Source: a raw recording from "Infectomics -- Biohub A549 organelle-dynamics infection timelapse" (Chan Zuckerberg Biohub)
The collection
Live A549 human lung adenocarcinoma cells carrying fluorescent reporters were filmed on Mantis, a correlative label-free and light-sheet microscope, to follow organelles during infection. With this marker there are 45 fields with dengue virus at MOI 5 (five wells) and 9 uninfected control fields (one well). Fields of one well can overlap, so they are not independent replicates.
This movie: one dengue field, not chosen for what it shows, so it may be uneventful. Left panel, fluorescence: green is SEC61B (endoplasmic reticulum), magenta is pAL40, a viral infection reporter. The record does not explain pAL40; from general knowledge, such flavivirus sensors are anchored in the endoplasmic reticulum and move into the nucleus once the viral protease cuts them. Right panel: label-free phase of the same field, one plane. 67 frames, 30 min apart, 3 h to 36 h after infection (taking the archive's 'hours post perturbation' as the first frame); 0.227 µm per pixel. Fluorescence is a projection that may not span the cells' whole depth, shown with gamma 0.7 and fixed contrast; the brightest parts can saturate. Bleaching, drift and focus are uncorrected.

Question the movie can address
Do the distribution and brightness of the reporter and the ER marker, and the cells' shape, number and behaviour, change over this period, and if so when and in which cells?

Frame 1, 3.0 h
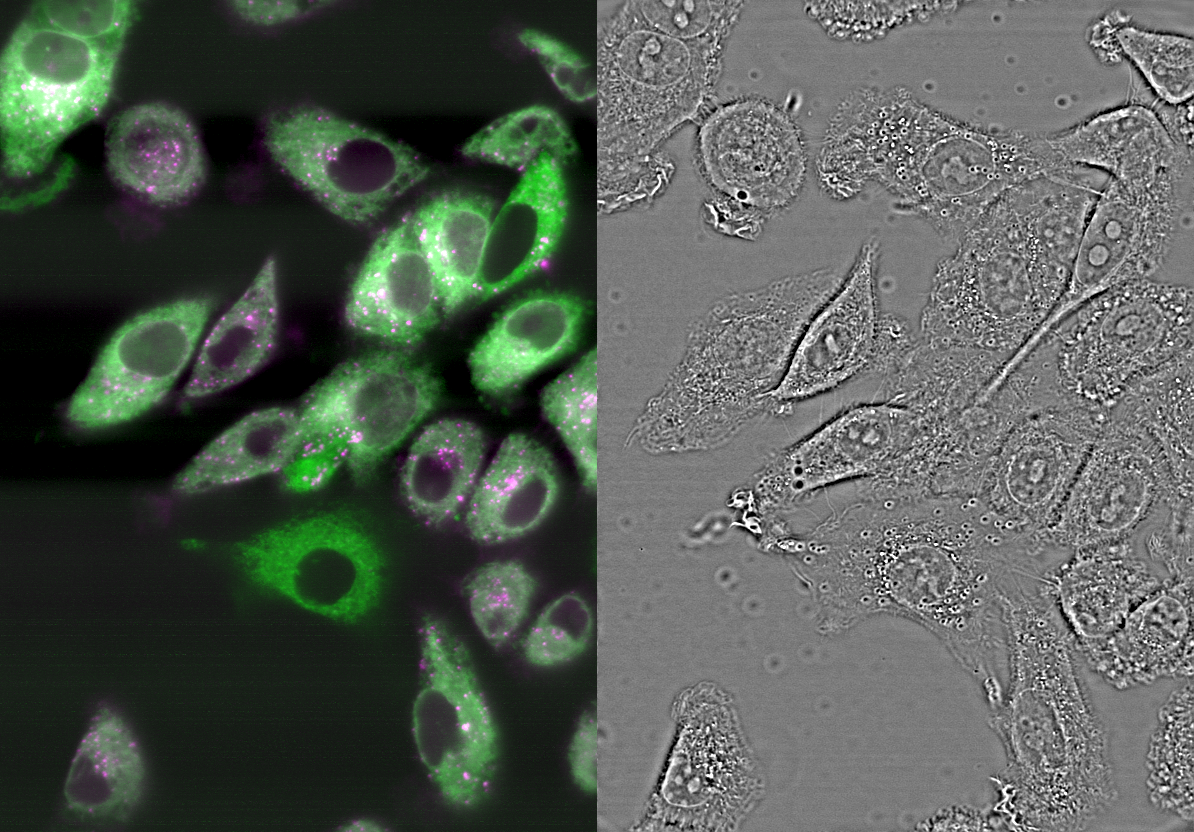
These A549 lung epithelial cells are in the opening hours of a dengue infection that will depend on their endoplasmic reticulum (ER). Dengue enters through endosomes and releases its RNA, which ER-bound ribosomes translate into one polyprotein threaded through the membrane. The viral protease NS2B-NS3 helps cut it, and replication then builds on remodelled ER. SEC61B, a subunit of the translocon, marks that membrane; pAL40, if it works like related sensors, sits on the ER until the protease frees it to enter the nucleus. The film can therefore ask which cells acquire protease activity, when, and what happens to their ER and survival.

At 3 h the cells look largely uninfected. SEC61B fills the cytoplasm and outlines nuclear envelopes, while pAL40 is cytoplasmic, both diffuse and in puncta, and no nucleus is clearly enriched. The puncta are probably reporter in lysosomes or aggregates, since viral protein should still be scarce. Expression varies: one well-spread cell below the central cluster has SEC61B but almost no pAL40, so it could be infected without reporting it. Phase shows mostly spread, adherent cells with intact nuclei and nucleoli, and some carry refractile perinuclear droplets or vesicles, possibly lipid.

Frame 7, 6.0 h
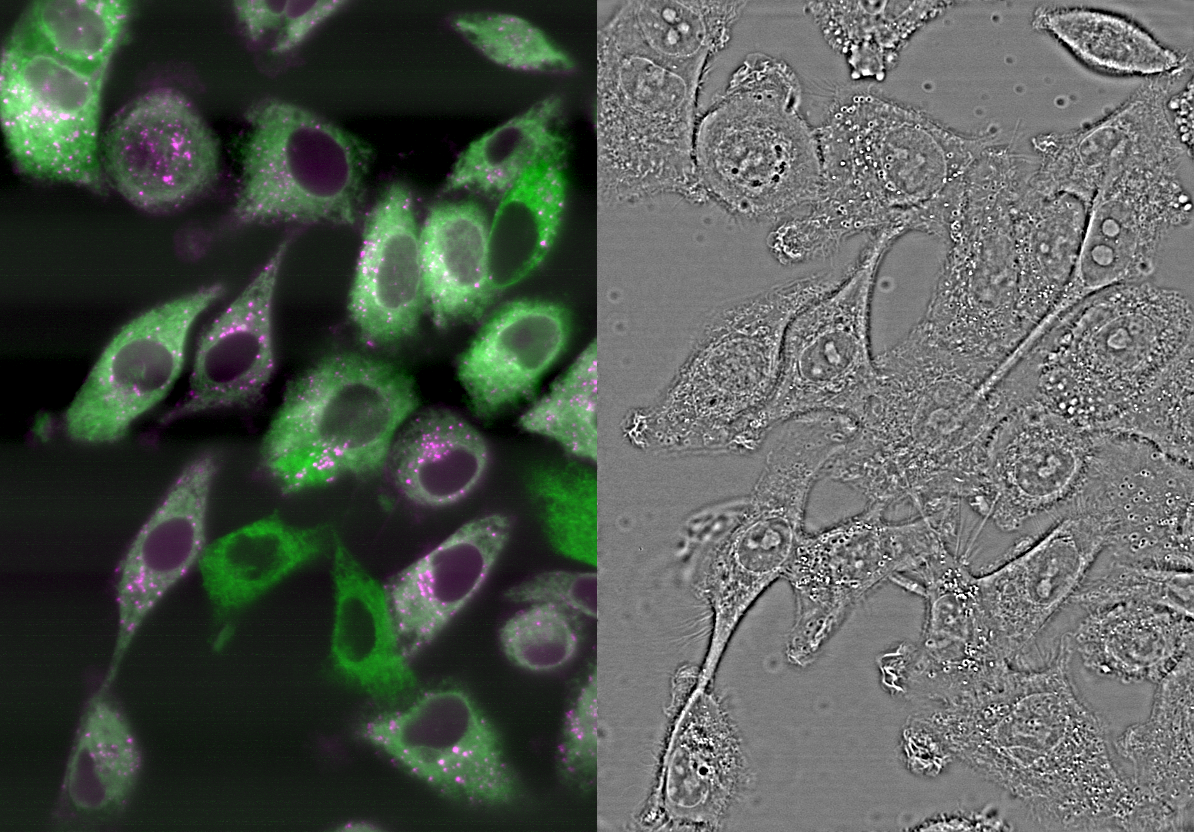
The cells are still carrying out normal growth and movement, with no clear sign of viral takeover. The SEC61B-positive, nearly pAL40-free cell divides: it is rounded at 4.5 h, its nuclear outline lost and its ER packed around a small central clearing, probably the chromosome and spindle region. By 5.0 h there are two daughters with SEC61B-outlined nuclei, so the ER has rebuilt nuclear envelopes within one 30-minute step, and by 6 h both have spread. Both inherit the mother's low pAL40, so this lineage may not report infection even if infected.

Neighbours migrate and change shape; one elongates toward the cell at the lower left, drawing out a thin tail. Several nuclei show a slightly clearer pAL40 haze, but it remains weak. It could be early cleaved reporter, or uncleaved background seen more easily where SEC61B is absent, so I would not call it translocation yet. The cytoplasmic puncta persist without a consistent rise.

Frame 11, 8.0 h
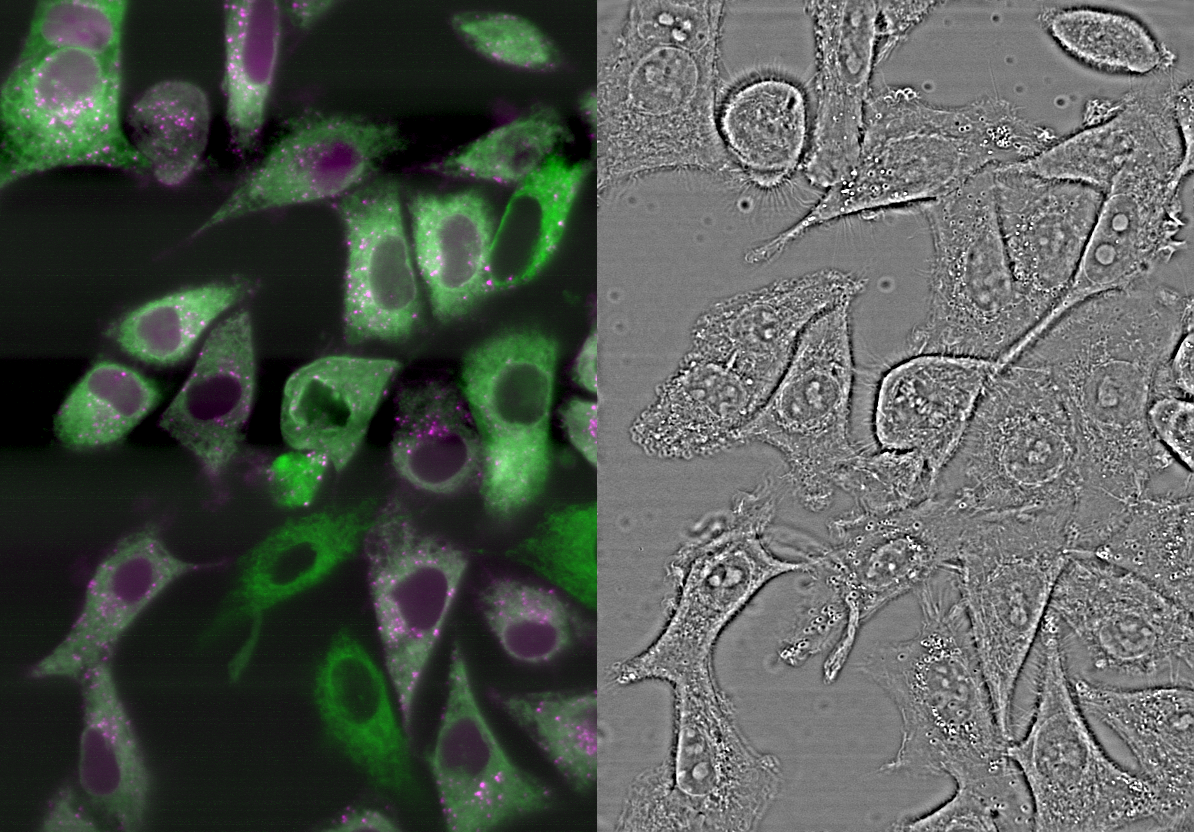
The cells are still cycling, so at 8 h dengue has not visibly stopped proliferation here. The spindle-shaped cell at the left of the group rounds up at 6.5 h with its ER in a ring around a clearing. By 7.0 h it has two daughters, which then re-spread. Both have a pAL40 haze in the nucleus, somewhat clearer than their mother's. Early protease cleavage could do this, but so could reporter enclosed or imported as the nuclear envelopes reformed, so division is a confounder for the readout.

A broad cell near the top avoids that confounder. It does not divide, yet its nuclear pAL40 roughly doubles from 6.5 to 8.0 h, from half the level of the cytoplasm to at least level with it. This is the first sustained rise and an early candidate for protease activity; a similar ER-anchored sensor begins entering nuclei about 8 h after dengue infection (PMC9640912).

The large central cell follows into mitosis: its nuclear outline is intact at 7.5 h, but at 8.0 h it has contracted, with dense ER around an irregular clearing, probably prometaphase or metaphase. Its rounding leaves a SEC61B-rich, puncta-bearing clump outside the main body, perhaps a retained lobe or an adhering fragment of another cell. The puncta-rich round cell at the upper left also contracts, trailing retraction fibres; mitosis or detachment both remain possible.

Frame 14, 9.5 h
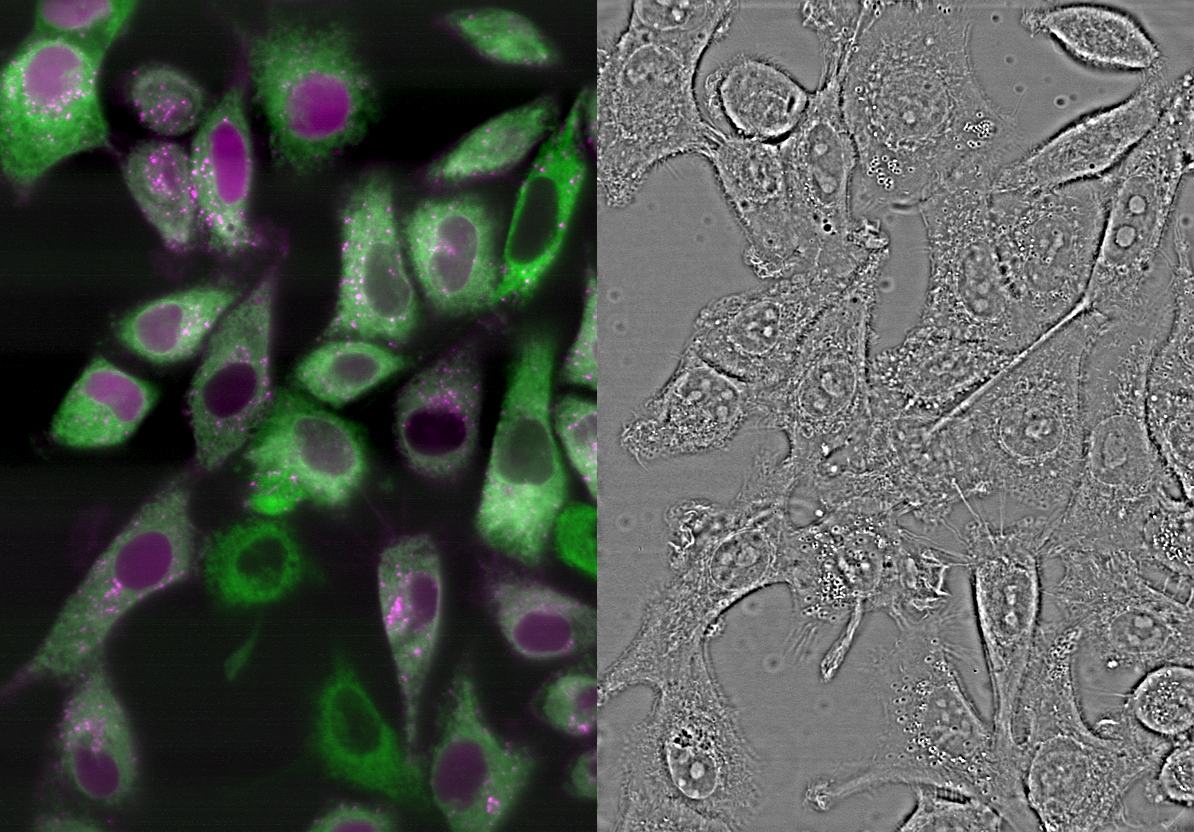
Two neighbouring cells near the top of the group now give the first convincing sign of viral protease activity. In the elongated cell and the broader one beside it, nuclear pAL40 was already visible at 8.0 h and strengthens through 9.5 h. Neither divides in this interval, so reassembly of the nuclear envelope cannot explain the rise. In the broader cell the cytoplasm becomes relatively SEC61B-dominated, as expected if NS2B-NS3 is releasing reporter from the ER; its spreading could contribute to the contrast. Both cells remain attached without obvious ER collapse. Other nuclei change less, so infection is probably advancing asynchronously.

The large central cell completes division: two blebbing daughters at 8.5 h have spread, with SEC61B-outlined nuclei, by 9.0 h. Their nuclear pAL40 stays weak, so division alone need not produce a strong signal. The puncta-rich round cell was mitotic, not dying: it forms two daughters by 8.5 h, one of which has since spread.

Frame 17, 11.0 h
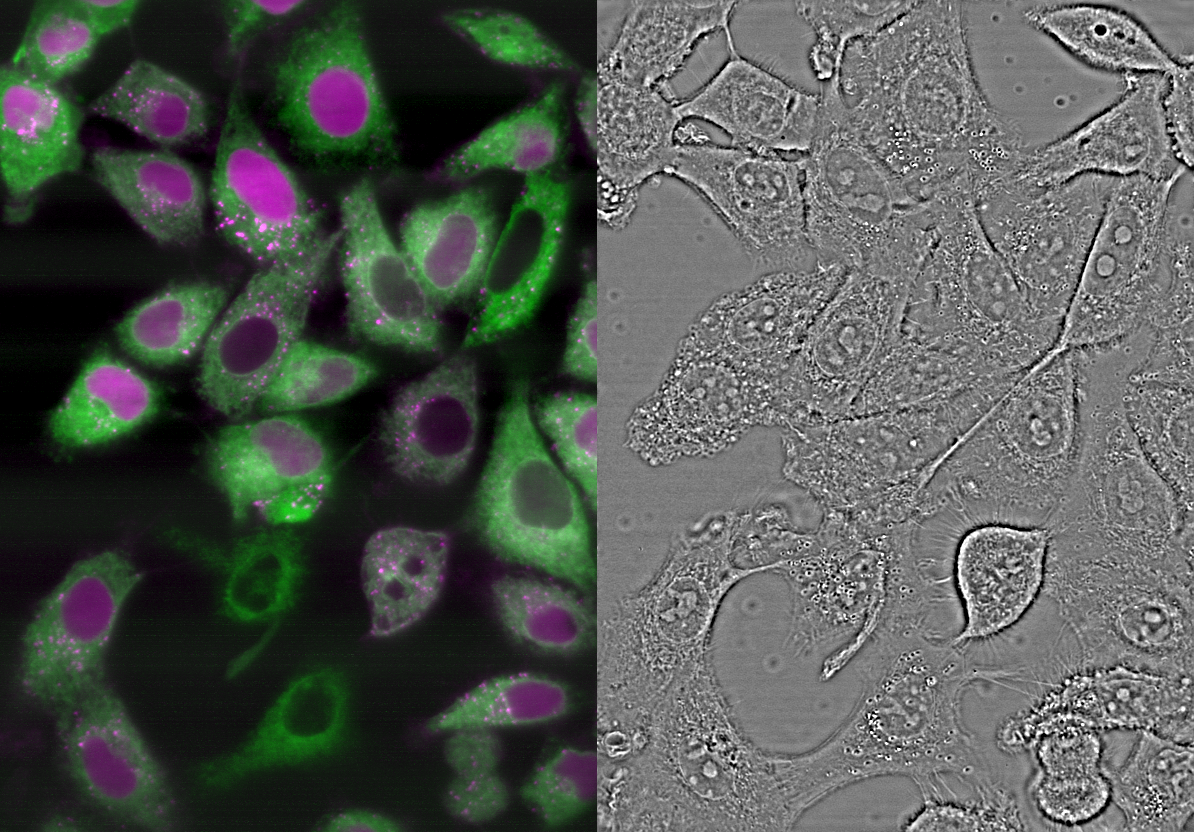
The two leading cells keep sending pAL40 into their nuclei, and more cells are joining them. The broader cell's nucleus now stands out evenly against SEC61B-dominated cytoplasm. The elongated cell spreads as its nuclear pAL40 approaches the display limit, but its puncta also brighten at one pole. Cleavage is therefore not simply emptying every cytoplasmic pool; the puncta may be reporter in lysosomes or aggregates. The paired cells at the left also gain nuclear pAL40 without dividing now, which supports ongoing protease activity, while several central nuclei remain weak.

Reporter-positive cells can still cycle. The large upper-left cell rounds at 10.5 h and loses its pAL40-filled nucleus; by 11.0 h two apparent daughters have nuclear pAL40, consistent with rapid reimport of soluble reporter. A lower-right cell is dumbbell-shaped, probably in cytokinesis. The lower-central spindle cell has contracted and lost its distinct nuclear signal, showing several clearings: mitosis or early death remain possible.

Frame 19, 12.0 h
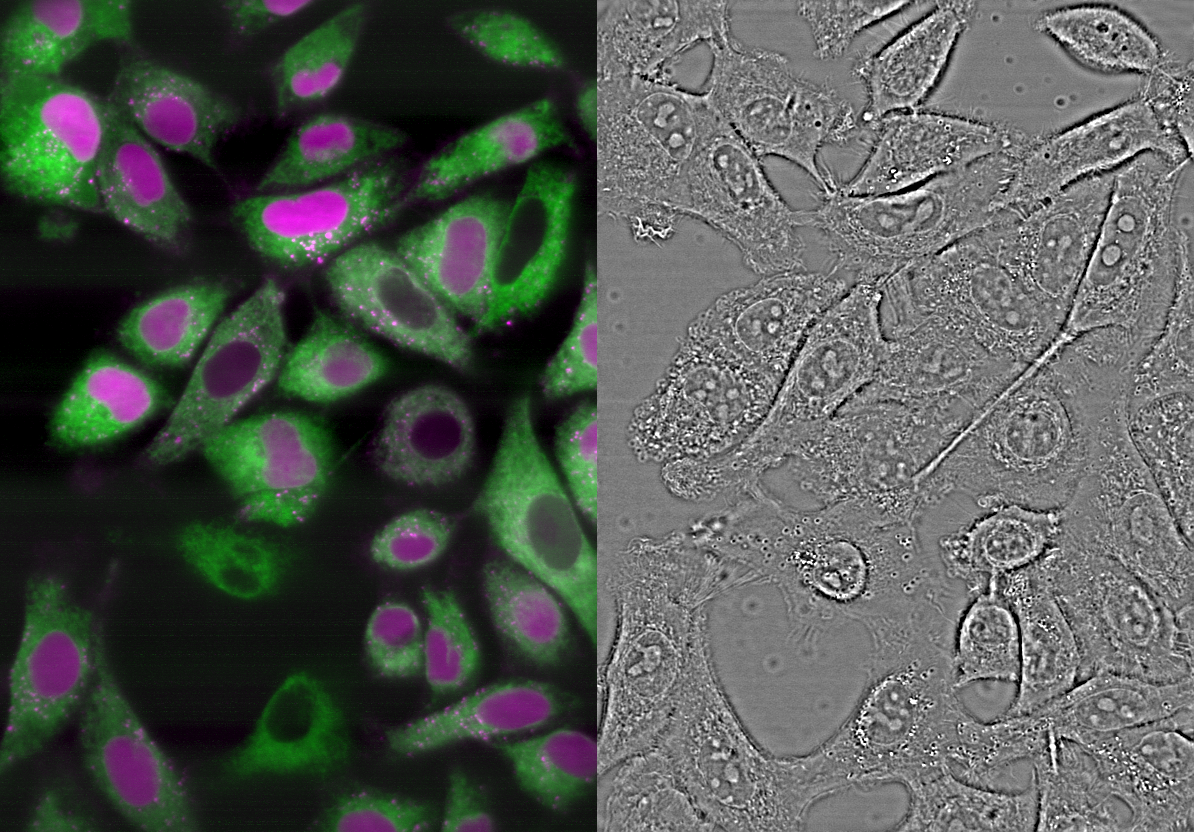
The cells that report protease activity are still completing mitosis, so at this stage cleavage does not block the cell cycle. The broad leading cell near the top rounds at 11.5 h and its pAL40-filled nucleus disappears. By 12.0 h two daughters lie there with pAL40 back in their nuclei. Envelope breakdown probably released already-cleaved reporter into the cytosol, and the rebuilt nuclei reimported it within 30 minutes, so this rapid return does not mean a new burst of cleavage.

The lower-central cell left open at 11.0 h was dividing, not dying: its two blebbing daughters at 11.5 h have distinct pAL40-positive nuclei by 12.0 h. The dumbbell-shaped cell has also separated, and its daughters regain nuclear signal.

The elongated leading cell stays undivided, its nucleus near the display limit and its puncta persisting. Several central nuclei remain weak, so cells still differ in protease activity, reporter level, or both. SEC61B shows no general ER collapse.

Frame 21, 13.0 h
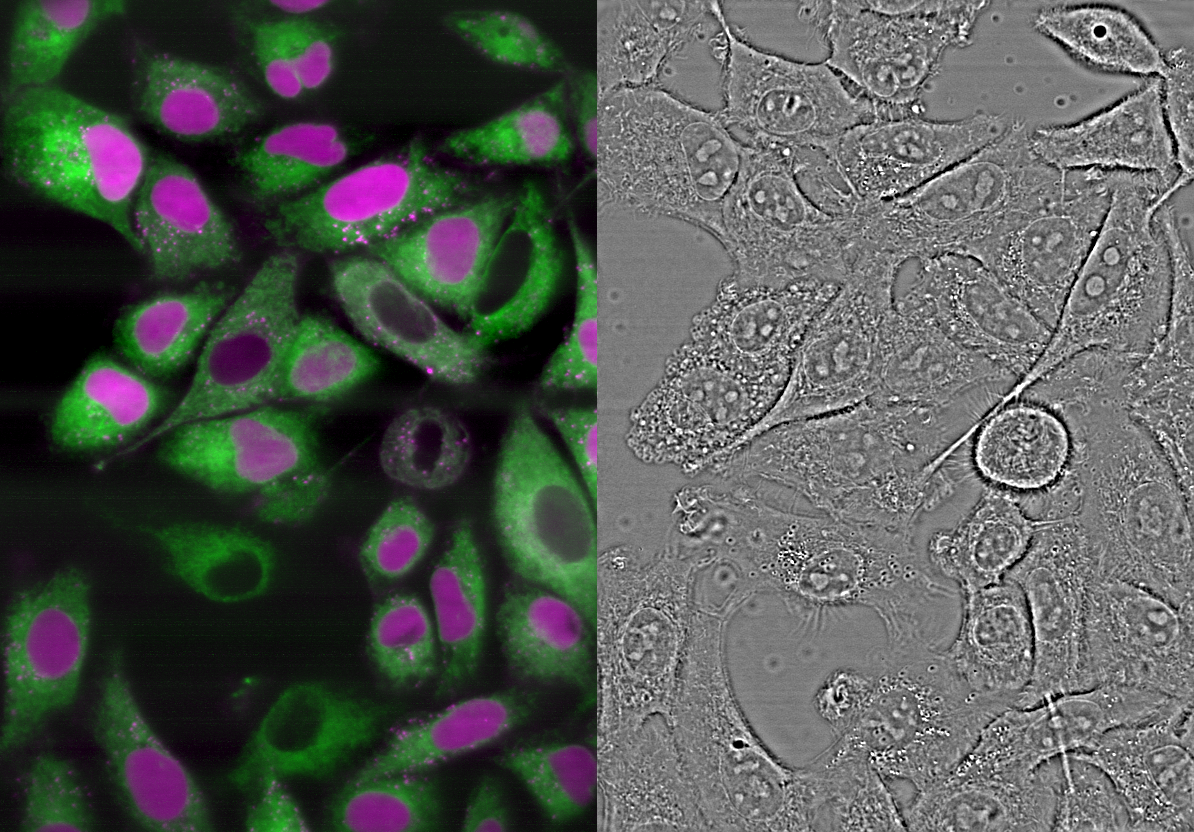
Protease reporting continues to spread unevenly, and cell division continues alongside it. Nuclear pAL40 strengthens in the upper-left cells and in the undivided cell just below the elongated leading cell, whose cytoplasm remains SEC61B-dominated. This fits continued cleavage by NS2B-NS3 and import of the freed reporter. The broad leading cell's two daughters spread with well-filled but indented or lobed nuclei, probably still reshaping after mitosis.

The rounded cell right of centre, with only faint nuclear pAL40, keeps a smooth nuclear outline at 12.5 h. By 13.0 h it is a sphere with short retraction fibres, its ER ringing a narrow clearing, probably around a metaphase plate. Its pAL40 puncta stay discrete, supporting a vesicular or aggregated pool rather than soluble reporter.

The elongated central cell and the large cell at the right still have dim nuclei, although pAL40 clearly overlaps SEC61B in their cytoplasm. That is expected for uncleaved reporter on the ER, so both are probably uninfected or at an earlier stage. The pAL40-poor lineage remains uninformative. SEC61B shows no collapse.

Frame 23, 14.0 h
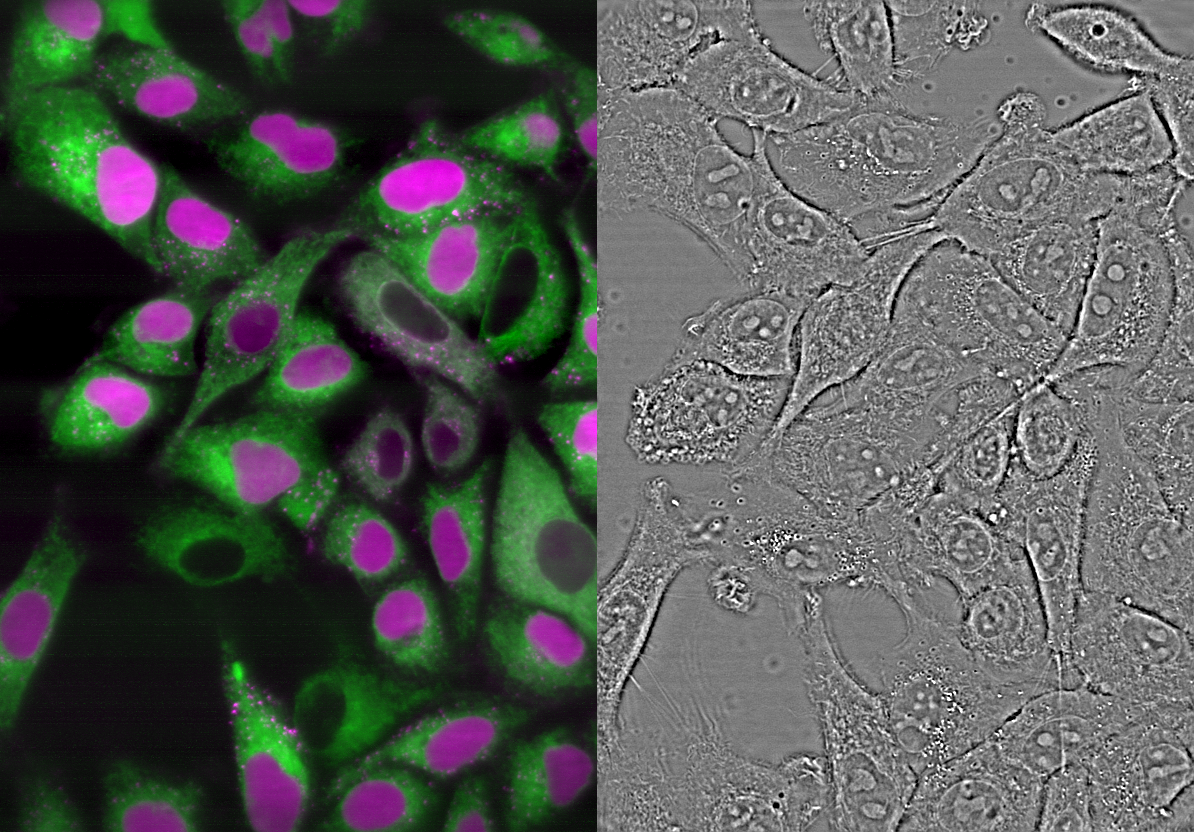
Viral protease reporting keeps spreading cell by cell. In the small cell beside the central spindle cell, nuclear pAL40 rises steadily from 13.0 to 14.0 h without division, as does that of the cell below the elongated leader, supporting continued cleavage and import.

The rounded cell completes mitosis: by 13.5 h it has two daughters, and by 14.0 h their nuclei still hold only faint pAL40 while both keep cytoplasmic puncta. This again shows that division alone does not fill a nucleus with reporter, so this lineage probably has little cleaved reporter.

The elongated central cell and the large right cell still hold pAL40 on the ER around dim nuclei. The right cell's nucleus has not gained on its cytoplasm since 12.0 h, so any active protease there remains below what the reporter shows.

The leading cell's daughters remain lobed two hours after mitosis, one more so, so simple post-mitotic reshaping is less convincing. No cell visibly dies.

